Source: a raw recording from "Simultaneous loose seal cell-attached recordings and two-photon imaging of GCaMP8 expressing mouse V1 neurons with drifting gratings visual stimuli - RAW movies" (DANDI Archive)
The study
The authors test jGCaMP8 calcium sensors in layer 2/3 neurons of mouse primary visual cortex. AAV with a synapsin promoter delivers the sensor, here jGCaMP8f, which brightens as calcium rises with firing. Lightly anaesthetised mice are imaged by two-photon microscopy through a craniotomy, while a loose-seal pipette records the action potentials of one neuron and full-field gratings drift before the opposite eye.

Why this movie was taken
It is one of many recordings pairing fluorescence with spikes, not chosen for its content. The field, about 140 µm deep, holds cell bodies and neuropil. Top: fluorescence. Bottom: the same field as dF/F against each pixel's 25th percentile in the clip, black -12.5% to white +98%. The recorded neuron, a putative pyramidal cell, is about 43% from the left and 53% from the top of each panel. Its spikes are not drawn. Gratings: 90° 1.8-3.8 s, 315° 5.8-7.8, 270° 9.8-11.8, 90° 13.8-15.8, 225° 17.8-19.8, 90° 21.8-23.8, 135° 25.8-27.8, 45° 29.8-31.8. The clip is a 32.79 s excerpt: 201 frames, each averaging 20 raw frames (122 Hz), about 0.16 s apart; 0.39 µm pixels. Smoothed; no motion or bleaching correction; may be rotated or mirrored.

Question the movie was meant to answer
How quickly and reliably does sensor fluorescence report action potentials?

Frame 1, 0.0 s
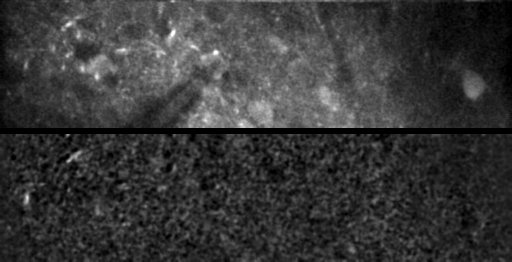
This is a patch of layer 2/3 in mouse visual cortex, where cell bodies sit in a felt of dendrites, axons and synapses. When a neuron fires, voltage-gated channels admit calcium, which binds the calmodulin part of jGCaMP8f and brightens it. Pumps and buffers then clear the calcium, so fluorescence decays, in other work within a few hundred milliseconds or less. Drifting gratings should drive neurons according to their preferred direction, while the loose-seal pipette logs one cell's spikes to set against its fluorescence. The dark diagonal shaft is probably that pipette, ending beside the recorded neuron.

At this moment, before the first grating, the tissue is mostly quiet. Several somata show resting sensor fluorescence, including an isolated one in the dim zone at the far end of the field, yet none stands out strongly in dF/F, and neither does the recorded cell. Resting brightness therefore reflects expression and resting calcium as much as activity. The exceptions are two short, thin processes on the side of the field with the brightest neurites, which sit well above their own baselines. These are probably dendrite or axon segments carrying spontaneous calcium, though slight tissue movement could mimic this in such fine structures. A single 0.16 s average cannot exclude isolated spikes elsewhere.

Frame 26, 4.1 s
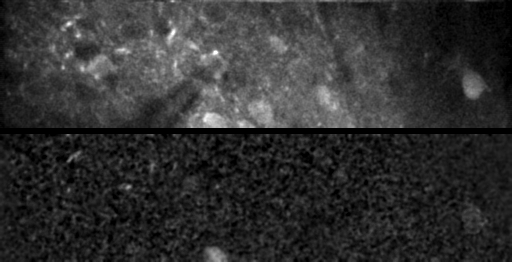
During the first grating (90°, 1.8-3.8 s), a soma at the field edge below the pipette tip probably fires two bursts. It brightens at 2.5 s, falls back to near baseline by 3.1 s, then climbs from 3.4 s to almost 100% dF/F at 3.6 s and is dimmer by 4.1 s, just after the grating ends. The bursts are about 1.1 s apart, close to one cycle of the 1 Hz grating, so stimulus phase or a network rhythm of similar pace may time them. Each begins as a rim around a darker centre, as expected when calcium enters across the plasma membrane and fills the cytoplasm first. By 4.1 s the interior outlasts the rim, probably because the nuclear signal clears more slowly. One trial cannot establish tuning.

The neuropil rises broadly with each burst, at 2.5 and 3.6 s, and falls back between them, so many boutons and fine dendrites are probably active together.

The recorded neuron shows no clear somatic rise, and its pipette logs no spikes. Two puncta beside it flare near 1.5 s and fade once the grating begins, so they probably belong to another cell's process. A soma farther from the pipette fires briefly at 0.5 s, so spontaneous activity continues. The slanted thin process stays raised throughout, and slight movement is its likelier cause.

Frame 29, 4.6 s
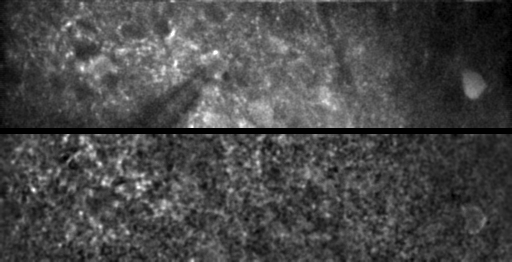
The neuropil switches on across much of the field for a third time, now with no grating on, while the previously active soma goes quiet. Fluorescence is low at 4.3 s, begins rising by 4.4 s and is brighter and strongly punctate at 4.6 s, most clearly on the side with the brightest neurites. The grain suggests calcium entering many axon boutons and fine dendrites at once. This volley is as strong as those at 2.5 and 3.6 s and follows the last by about 1 s, so a network rhythm that outlasts the stimulus is plausible. In other anaesthetised mouse cortex, layer 2/3 up states recurred at about 0.9 Hz and lasted about 0.4 s [PMC9950142]. A delayed response to grating offset is also possible, and focus drift could add to it.

No cell body clearly joins in: the recorded neuron shows no distinct rise, and some resting somata now blend into brighter surroundings. Local input may be active without strong somatic firing. The soma that burst has faded to about a quarter of its peak by 4.4 s and is brighter inside than at its rim, as cytoplasmic calcium clears first and jGCaMP8f unbinds it.

The slanted process now has dark flanks, and the isolated far soma only a raised outline, which favours slight movement.

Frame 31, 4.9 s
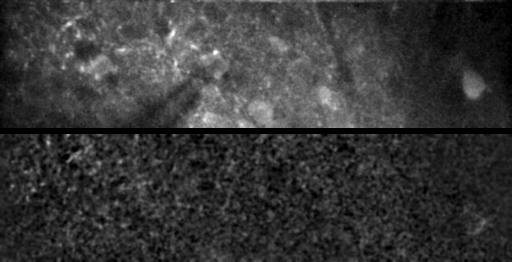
The neuropil event is ending: calcium in the fine processes falls back within about 0.3 s. The activity is strong at 4.6 s and patchier and weaker at 4.8 s. By 4.9 s most of the field is near baseline, with a few raised points left among the brightest neurites. Input has probably stopped, and boutons and thin dendrites, with much membrane for their volume, pump calcium out quickly while jGCaMP8f releases it. Rising and falling within about half a second fits a brief synchronous volley better than sustained drive, though an offset response remains possible.

Several somata, including the recorded neuron, stand out again in raw fluorescence without a dF/F rise. They regain contrast because the surrounding neuropil dims, not because they visibly fire.

The slanted process and one edge of the isolated far soma stay raised while the neuropil fades. Their signal is therefore largely separate from the volley and still looks like slight movement, which makes movement a less likely cause of the whole event, without excluding a focus shift.

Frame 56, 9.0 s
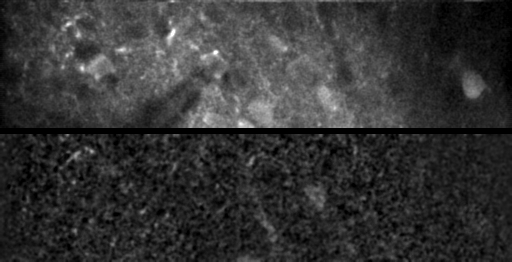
Two somata probably fire here, and the neuropil keeps producing volleys. A soma at the field edge, beyond the one that burst to 90°, brightens sharply at 5.2 s between gratings and is mostly clear by 5.4 s, which fits a brief spontaneous burst with fast removal of calcium. Late in the 315° grating (5.8-7.8 s), a soma beyond the recorded cell from the pipette rises more modestly, to about 20% dF/F at 7.5 and 7.7 s, and has faded by 7.9 s. One trial does not establish tuning.

A few puncta and short neurites brighten at 6.2 s, then boutons and fine dendrites light up broadly at 6.4 s, about 0.6 s after grating onset, with a smaller peak near 7.0 s. A larger volley peaks at 8.2 s, about 0.4 s after offset, and is quiet by 9.0 s. Volleys therefore come both during and after gratings, so visual drive, offset responses and a slow network rhythm all remain possible.

From 8.7 s a patch beside the soma that fired late in the grating and a separate thin, oblique process are weakly raised, perhaps a neighbouring cell and a dendrite. The recorded neuron shows no clear rise, and its pipette logs no spikes.

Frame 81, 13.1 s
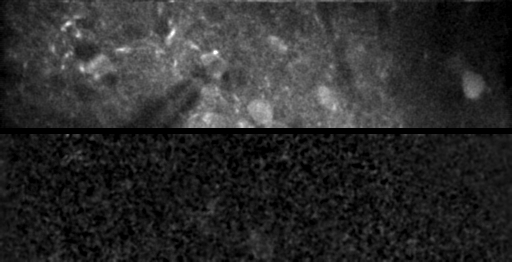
The neuropil fires two separate volleys during the 270° grating (9.8-11.8 s). Many boutons and fine dendrites are active at 10.3 s, back to baseline by 10.8 s, active again around 11.1-11.3 s and near baseline by 11.8 s. The spacing of about 1 s could reflect successive cycles of the 1 Hz grating or a network rhythm of similar pace. A raised crescent on the isolated far soma at 10.3 s suggests a slight shift adds to the signal. The field then stays quiet until 13.1 s, with no volley after this offset, unlike those at 4.6 and 8.2 s, so grating offset alone does not reliably evoke one.

Before the grating, at 9.3 s, puncta among the brightest neurites flare briefly, probably local axonal or dendritic calcium. At 12.5 s a soma at the field edge beside the pipette shaft, weakly raised at 10.8 s too, brightens for a single 0.16 s average and is almost gone by 12.6 s. It probably fired briefly between gratings.

At 13.1 s the recorded neuron and a soma nearer the field edge show faint patches, too close to noise to call firing.

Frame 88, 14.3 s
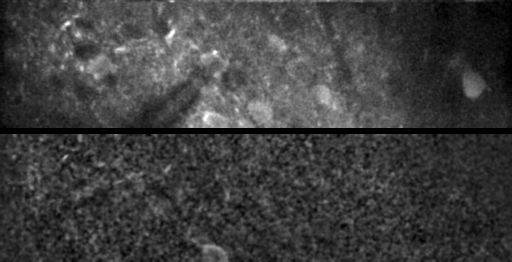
The recorded neuron fires two action potentials at 13.3 s, by the pipette record, and faint calcium fills its soma. Its dF/F reaches roughly 13-15% in that 0.16 s average while the surrounding neuropil is near 2%, falls by 13.4 s and is gone by 13.6 s. Two spikes admit little calcium and jGCaMP8f releases it quickly, so the signal stands only about three times above noise. The firing comes between gratings. A small neuropil rise follows at 13.4 s, when a soma farther from the pipette also brightens, then clears by 13.8 s, so all three may share a spontaneous input.

The soma at the field edge below the pipette tip probably fires again as 90° returns (13.8-15.8 s). It is silent at 14.1 s but has a bright rim at 14.3 s, about 0.5 s after onset. The rim again fits calcium entering the cytoplasm before the nucleus. Its first burst in the earlier 90° trial came about 0.7 s after onset, so the repeat makes a 90° preference more plausible.

Neuropil also rises between 14.1 and 14.3 s, mainly among the brightest neurites, which fits visual drive reaching boutons and fine dendrites, though spontaneous input remains possible. The thin segments sharpen earlier, from 13.9 s, and may partly reflect slight movement.

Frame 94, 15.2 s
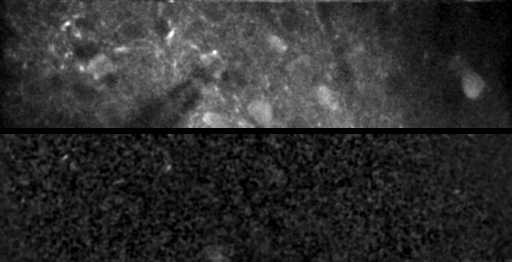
The soma at the field edge below the pipette tip finishes its burst well before the 90° grating ends. Its rim stays raised at 14.4 s and is strongest at 14.6-14.8 s. By 14.9 s the rim has dimmed and the interior is evenly filled, leaving only a faint central patch at 15.2 s. This repeats the rim-then-fill sequence of the first 90° trial, supporting calcium entry into the cytoplasm and slower nuclear clearance. Firing has probably stopped or become sparse with the stimulus still on; adaptation, inhibition or the passing grating's phase could each explain that.

The neuropil peaks earlier, at 14.4 s, fades through 14.8 s and is quiet by 14.9 s. Soma and neuropil therefore overlap here, perhaps through shared visual drive or a spontaneous up state. Neuropil activity too ends before the grating does, so it does not simply follow stimulus duration.

The thin slanted segments outlast the neuropil, again favouring slight movement. The recorded neuron shows no distinct rise.

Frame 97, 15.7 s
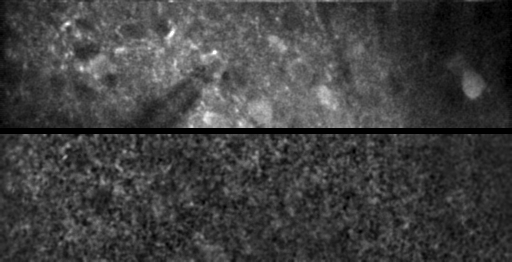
The neuropil is switching on for a second time within the same 90° grating. It stays quiet from 15.2 to 15.6 s, then rises at 15.7 s in a fine grain across much of the field, most strongly among the brightest neurites. Many boutons and fine dendrites are probably taking up calcium together. This rise begins just before the grating ends, so it is not an offset response. Coming about 1.3 s after the 14.4 s peak, it could reflect another phase of the drifting grating or a slow network rhythm under anaesthesia.

A soma among those neurites stays near baseline and shows as a dark patch within the raised neuropil. This fits local input without strong firing there, and argues against a uniform brightness change. The soma below the pipette tip loses its central patch by 15.6 s and is only faintly raised at 15.7 s, too little to call a new burst. The pipette logs one spike from the recorded neuron at 15.4 s, yet its soma changes by only about 6% dF/F, which could not be recognised as a spike without the electrical record.

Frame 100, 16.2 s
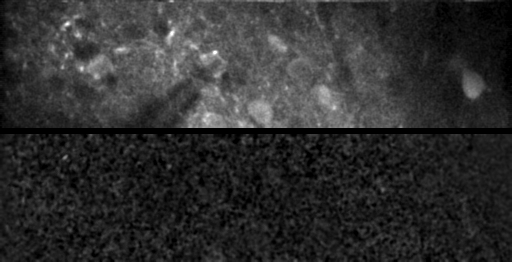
The second neuropil volley of this grating is over, and calcium in the boutons and fine dendrites has returned to near baseline. The fine grain is still raised but patchier at 15.9 s, mostly gone at 16.1 s and quiet by 16.2 s. The whole event lasted roughly half a second, much like the volley at 4.4-4.9 s, which again suggests a brief synchronous burst of input followed by rapid calcium extrusion and release from jGCaMP8f. Its end falls near grating offset at 15.8 s, but earlier volleys ended mid-stimulus, so loss of visual drive need not be the cause.

The soma among the brightest neurites stays near baseline as its surroundings fade, so it shows no sign of a delayed burst. The faint signal below the pipette tip does not grow either. The recorded neuron's outline sharpens as the neuropil dims, without a dF/F rise.

An outline around the isolated far soma at 15.9 s suggests slight movement, as does the slanted segment, which outlasts the volley.

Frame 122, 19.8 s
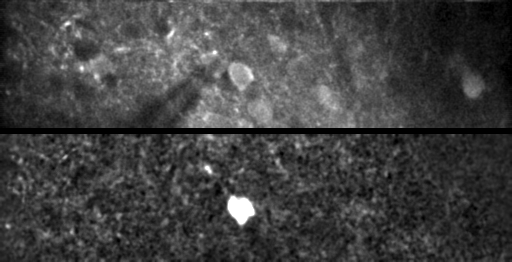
A neuron immediately beside the recorded cell, on the side away from the pipette, is probably firing in repeated bursts through the 225° grating (17.8-19.8 s). It blends into the neuropil through 17.4 s and shows a faint rim at 18.0 s, about 0.2 s after onset. It reaches about 75% dF/F at 18.5 s, sinks to about 50% at 19.0 s, then rises in steps to the top of the scale at 19.7-19.8 s. jGCaMP8f is too fast for sensor lag alone to explain this, so spiking probably waxes and wanes, perhaps with the 1 Hz grating, and later bursts add calcium before the earlier load is cleared. Slower sensor decay may help, since in brain-slice boutons ten spikes slowed jGCaMP8f decay about threefold [PMC12045362]. The neuron showed no clear response to 90°, 315° or 270°, which hints at selectivity for 225°.

The recorded neuron, the soma touching the pipette tip, shows no rise, and its pipette logs no spikes during this grating, so the train belongs to a neighbour.

Neuropil is weakly active around grating onset and at 18.5 s, then rises more clearly at 19.8 s with a bright punctum. The isolated far soma loses definition then, so a focus shift may contribute, though not to the earlier climb.

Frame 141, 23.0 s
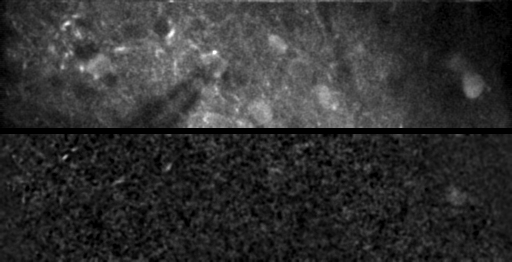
The neuron beside the recorded cell stops its train as the 225° grating ends, and its calcium is cleared within about a second and a half. Its dF/F stays near the top of the scale until 20.0 s, then falls to a moderate patch at 20.3 s, a trace at 20.8 s and baseline by 21.3 s. The residual signal is rounder and more central than at its peak, which fits cytoplasmic calcium being pumped out first while the nucleus lags. The drop at offset supports visual drive, though one trial cannot prove tuning.

Several puncta, a short process and a faint patch resembling another soma flash between 20.2 and 20.5 s and are mostly gone by 20.8 s, probably local axonal or dendritic calcium with perhaps a brief somatic discharge.

When 90° returns at 21.8 s, boutons and fine dendrites are active again by 22.1 s, a volley like those that followed the earlier 90° onsets, and fade by 23.0 s. The neuron below the pipette tip has not responded by then, although it fired within 0.7 s of onset in both earlier 90° trials, so its 90° preference looks less certain. The dim body beside the isolated far soma is weakly raised, perhaps through slight movement. The recorded neuron shows no rise, and its pipette logs no spikes.

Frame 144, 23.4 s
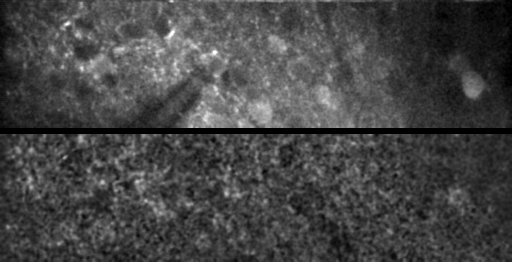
The neuropil is switching on again, now about 1.4 s into the third 90° grating. Calcium in boutons and fine dendrites is near baseline at 23.0 s, rises slightly at 23.1 s, spreads at 23.3 s and forms a clear grain across much of the field by 23.4 s, strongest among the brightest neurites. This again fits many small processes being recruited nearly together. It is the second volley of this grating, 1.3 s after the one at 22.1 s. The earlier 90° trials also gave two, about 0.6-0.7 and 1.8-1.9 s after onset, against 0.3 and 1.6 s here. The pattern repeats with a shift of about 0.3 s, so the grating may drive successive cycles loosely or reset a slow network rhythm under anaesthesia.

No soma clearly joins in. The neuron below the pipette tip shows no bright rim, so its 90° response remains unconfirmed. A small patch beside the recorded neuron rises with the neuropil, without a distinct somatic signal.

The slanted segment weakens as the neuropil brightens, and the dim body by the isolated far soma fades and returns, both consistent with slight movement.

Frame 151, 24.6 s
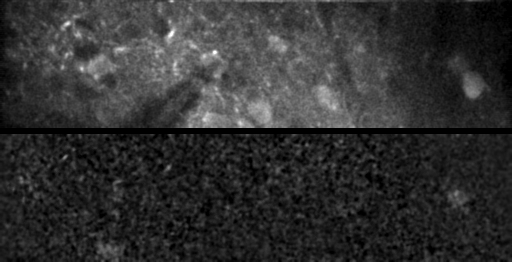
The neuropil produces two separate volleys, and a soma joins the second. The first fades through 23.6 s and is near baseline by 23.8 s, as the third 90° grating ends. Many boutons and fine dendrites light up again at 24.1-24.3 s, the strongest neuropil signal so far, then mostly clear by 24.4 s. This second peak comes about 0.3 s after offset and only 0.7 s after the previous one. Grating offset may therefore shift or trigger an ongoing network rhythm.

The neuron at the field edge beside the pipette shaft, probably the one active at 12.5 s, is quiet at 23.9 s, bright by 24.1 s, filled and brightest at 24.3 s, and already much dimmer at 24.4 s. It probably fired a brief burst driven by the same input, with calcium cleared and jGCaMP8f unbinding quickly.

The neuron below the pipette tip never responds clearly, weakening its 90° preference. The pipette logs one spike from the recorded neuron at 23.6 s, but its soma does not rise above the surrounding neuropil, so that spike goes unreported by fluorescence at this averaging. The dim body beside the far soma stays raised and peaks at 24.3 s, so a calcium contribution is possible alongside movement.

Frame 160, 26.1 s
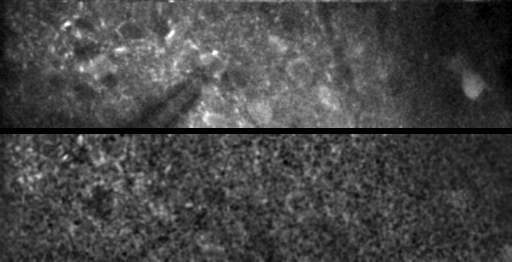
The neuropil cycles through two more volleys at a fairly regular pace. Calcium in boutons and fine dendrites starts rising by 24.9 s, makes a weak, grainy peak around 25.1 s, and is near baseline by 25.6 s. It is up again at 26.1 s, strongest among the brightest neurites. After the peaks near 23.4 and 24.3 s, this gives a spacing of roughly 0.8-1 s. The 25.1 s volley falls between gratings, which favours a slow network rhythm near 1 Hz, as reported in other anaesthetised cortex. The rise at 26.1 s follows 135° onset by only 0.3 s, so visual drive could contribute.

The soma among the brightest neurites again stays dark within the volley, and the recorded neuron shows no rise. A faint rim-like patch below the pipette tip is too weak to call firing. The neuron beside the shaft keeps a residual trace at 24.6 s, gone by 24.9 s, so its burst was brief.

The slanted segment flashes at 25.9 s, probably through slight movement. The dim body beside the far soma fades as the neuropil rises, so it is not driven by these volleys.

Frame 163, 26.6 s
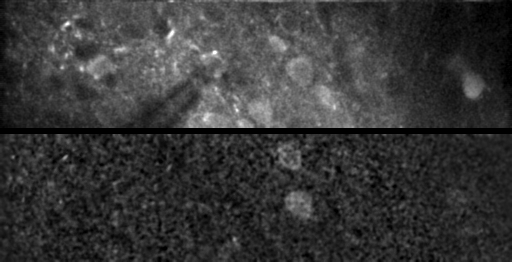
A neuron on the far side of the recorded cell from the pipette probably fires a brief, strong burst about 0.4 s after 135° onset. It has at most a faint rim at 26.1 s, then reaches the top of the dF/F scale by 26.2 s around a dimmer centre. At 26.4 s it is dimmer and evenly filled, and at 26.6 s it is fading further. Calcium probably rushes into the cytoplasm and reaches the nucleus late, while pumping and fast unbinding from jGCaMP8f dim the rim. This is the soma that rose weakly late in the 315° grating, the same orientation drifting the opposite way, so orientation tuning is plausible.

As it fades, a second soma nearer the field edge develops a weak rim at 26.4 s that persists at 26.6 s, perhaps from fewer spikes. The neuron below the pipette tip, which burst in two 90° gratings, also brightens briefly to about a third of full scale at 26.2 s, so it is not driven by 90° alone.

The first burst overlaps the neuropil volley, which is still up at 26.2 s and quiet by 26.6 s. Volley input may have helped trigger it, with or without tuning to 135°. The far soma's outline at 26.2 s suggests slight movement, far too small to explain the burst. The recorded neuron shows no clear rise.

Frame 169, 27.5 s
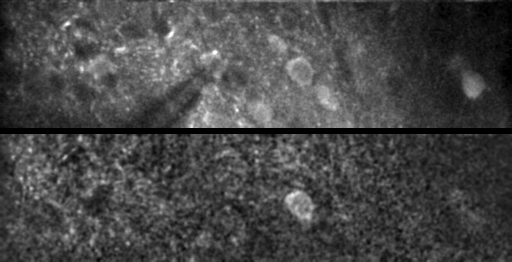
The neuron beyond the recorded cell from the pipette fires a second strong burst within the 135° grating, again as the neuropil volley arrives. Its calcium from the first burst drains from 26.6 s to a trace at 27.1 s and near baseline at 27.2 s. It stirs faintly at 27.4 s, then shows a bright rim around a dimmer centre at 27.5 s, again consistent with fresh calcium entering the cytoplasm before the nucleus.

The neuropil stays quiet through 27.2 s, rises at 27.4 s and is grainy and broad by 27.5 s. The roughly 1.3 s between bursts could reflect a grating phase or the slow rhythm, whose pace is less regular than I suggested.

The weaker soma nearer the field edge fades by 27.0 s, then brightens again at 27.2 s, before the volley. It followed its neighbour last time and precedes it now, so the two have no fixed order. The edge soma that burst at 5.2 s also brightens for one 0.16 s average at 27.2 s, perhaps from one or a few spikes. The soma among the brightest neurites stays dark, and the recorded neuron shows no rise.

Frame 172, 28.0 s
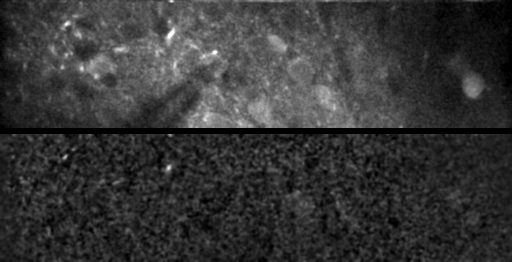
The neuron beyond the recorded cell from the pipette has stopped firing strongly, and its calcium is draining together with the neuropil volley. The soma's bright rim at 27.5 s gives way to a dimmer, even fill at 27.7 s, a diffuse patch at 27.9 s and only a trace at 28.0 s. This repeats the rim-then-fill sequence of its first burst, again fitting rapid cytoplasmic clearance with a lagging nucleus. The fall begins before the 135° grating ends at 27.8 s, so loss of the stimulus did not start it.

Boutons and fine dendrites remain active at 27.7 s, are mostly down by 27.9 s and quiet by 28.0 s, giving another volley of about half a second. Two bursts paired with two volleys suggest that shared input helps drive this neuron, although most earlier volleys left it silent, so 135° drive probably matters too.

The soma among the brightest neurites shows no delayed burst, and the recorded neuron no rise. The short process that flashed at 20.5 s, well apart from the slanted segment, brightens again at 28.0 s, through local calcium or slight movement.

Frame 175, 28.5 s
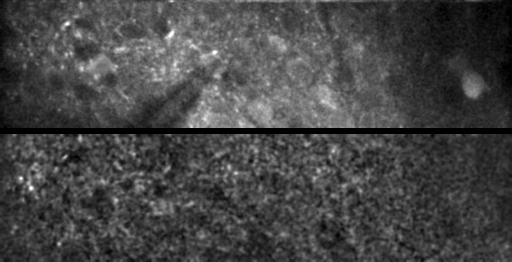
Boutons and fine dendrites are entering another volley about 0.7 s after the 135° grating ended. Their calcium stays low at 28.0 and 28.2 s, stirs slightly at 28.4 s, then rises in a broad grain by 28.5 s. This delay is within the range of the volleys peaking near 4.6, 8.2 and 24.1 s, 0.3-0.8 s after their offsets, but activity also follows the 27.5 s volley by about 1 s. Grating offset may therefore be adjusting an ongoing slow rhythm rather than evoking a separate response.

Two puncta at the edge of the bright-neurite zone are already strong at 28.4 s and persist at 28.5 s, probably boutons or a dendritic segment recruited early.

No soma clearly joins. The neuron that burst twice to 135° loses its last trace and is not re-excited, although this volley peaks almost as high as the one at 27.5 s. That suggests volley input alone is not enough to drive it without the grating. The soma among the brightest neurites again stays dark, and the recorded neuron shows no rise. The short process that flashed at 28.0 s fades by 28.4 s.

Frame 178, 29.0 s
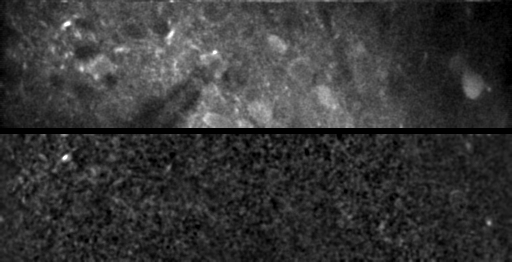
The neuropil volley ends after an ordinary peak. Calcium in boutons and fine dendrites is highest at 28.5 s, slightly lower at 28.7 s, much lower by 28.9 s and mostly quiet at 29.0 s, and the two early puncta fade with it. The input was probably brief, followed by rapid extrusion and release from jGCaMP8f. No soma fires during or after it, including the recorded neuron and the cell that burst twice to 135°. Because this volley peaked about as high as earlier ones, that cell's silence suggests it needs the grating as well as network input, though the rise from the preceding trough was about a third smaller than at 27.5 s.

A short process among the brightest neurites flashes only at 28.9 s, perhaps local calcium. At 29.0 s the slanted segment, a punctum beside the isolated far soma and the outline of its dim neighbour rise together, which favours slight movement. Somata regain contrast mainly because the neuropil around them dims. The isolated far soma, which has little neuropil around it, is not blurred during volleys, and sideways shifts do not follow them, so movement is unlikely to create the slow rhythm, although a small focus change cannot be excluded.

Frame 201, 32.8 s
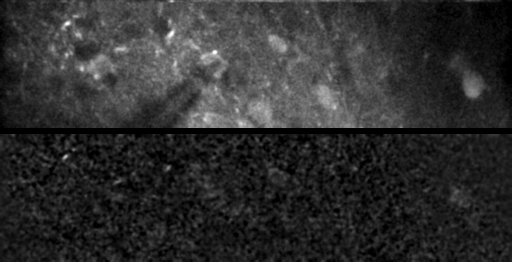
The recorded neuron fires its strongest burst late in the 45° grating (29.8-31.8 s), and its calcium becomes plainly visible. The pipette logs two spikes at 31.3 s, when its soma rises to about 20% dF/F for one 0.16 s average. It then logs seven at 31.7-31.9 s, when the soma climbs from baseline to 33% at 31.8 s and about 70% at 32.0 s as a thick ring around a darker centre, fitting calcium in the cytoplasm around the nucleus. Pumping and fast unbinding bring it to 25% at 32.1 s and under 10% by 32.6 s. A single spike at 29.7 s gave no clear somatic signal. Two puncta beside the soma flare at 29.8-30.0 s, but they did so near 1.5 s without a spike, so they probably belong to another cell.

The neighbour that fired to 225° also responds, rising in steps to about 50% at 30.7 s and again at 31.3 s, and clearing by 32.5 s. The gratings share an orientation but drift oppositely, so orientation selectivity with stronger drive from 225° is plausible. A soma farther from the pipette fires at 29.3 s during a neuropil volley and fades by 30.2 s, before any visual response is likely.

A branched process beside the pipette flashes at 32.1 s, just after the burst, perhaps a dendrite of the recorded neuron or a passing axon. By 32.8 s most activity has cleared.

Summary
Action potentials open voltage-gated calcium channels; calcium binds jGCaMP8f and brightens it, and extrusion, buffering and unbinding dim it again. The recorded neuron fired sparsely and showed one unmistakable transient: seven spikes at 31.7-31.9 s, late in the 45° grating, lifted its soma to about 70% dF/F at 32.0 s. Two spikes at 13.3 and at 31.3 s gave faint, brief rises. Its immediate neighbour fired in repeated bursts through 225°, peaking at 19.8 s, and more weakly to 45°. Another cell burst twice during 135° (26.2 and 27.5 s) and rose weakly late in 315°. A cell below the pipette tip burst in two 90° gratings (2.5 and 3.6 s, then 14.3-14.8 s) but not the third, and briefly in 135°. Other somata fired between gratings (0.5, 5.2, 12.5, 24.1-24.3 and 29.3 s).

The neuropil lit up in volleys of roughly half a second, typically about 1 s apart, during and between gratings. These probably reflect synchronous input to boutons and fine dendrites.

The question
The movie gives a partial answer. Fluorescence followed firing quickly: after seven spikes the soma went from baseline to about 70% within two 0.16 s averages, then fell to 25% in the next one and under 10% within about 0.6 s. These times include spiking and calcium clearance, and averaging hides the true rise.

Reliability depended on spike number. Both two-spike events gave small rises, about 13-20%, the weaker only some three times noise. None of the three lone spikes (15.4, 23.6 and 29.7 s) gave a rise recognisable without the electrical record. In another recording from this mouse, eight spikes likewise gave about 80% and lone spikes only a few per cent. With so few events, and 20 raw frames averaged, this does not test single-spike detection; the 122 Hz data aligned to spikes are needed.

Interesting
First, somatic bursts often start as a bright rim and end as an even or central fill (2.5-4.1, 14.6-14.9, 26.2-26.6 s). I am fairly confident of the pattern, less so of the cause. Calcium crossed the nuclear envelope without measurable delay in hippocampal neurons [PMC1950097], so slower nuclear clearance or sensor unbinding may matter more than a barrier. A nuclear marker with faster sampling would test it.

Second, a neuropil volley peaked 0.3-0.7 s after the onset of all eight gratings, more often than random alignment would give, yet volleys also recurred between gratings. Gratings may reset a slow rhythm; up states near 0.9 Hz are known in anaesthetised mouse cortex [PMC9950142]. The gratings also drift at 1 Hz, so visual drive on each cycle is an alternative. My confidence is moderate. Field potentials, blank trials and another grating speed would separate these.

Third, two neurons responded to opposite directions of one orientation: 225° and 45° in one, 135° and, weakly, 315° in the other. This suggests orientation tuning with a direction bias, but with one trial each I hold it weakly. Repeated, randomised gratings would test it.

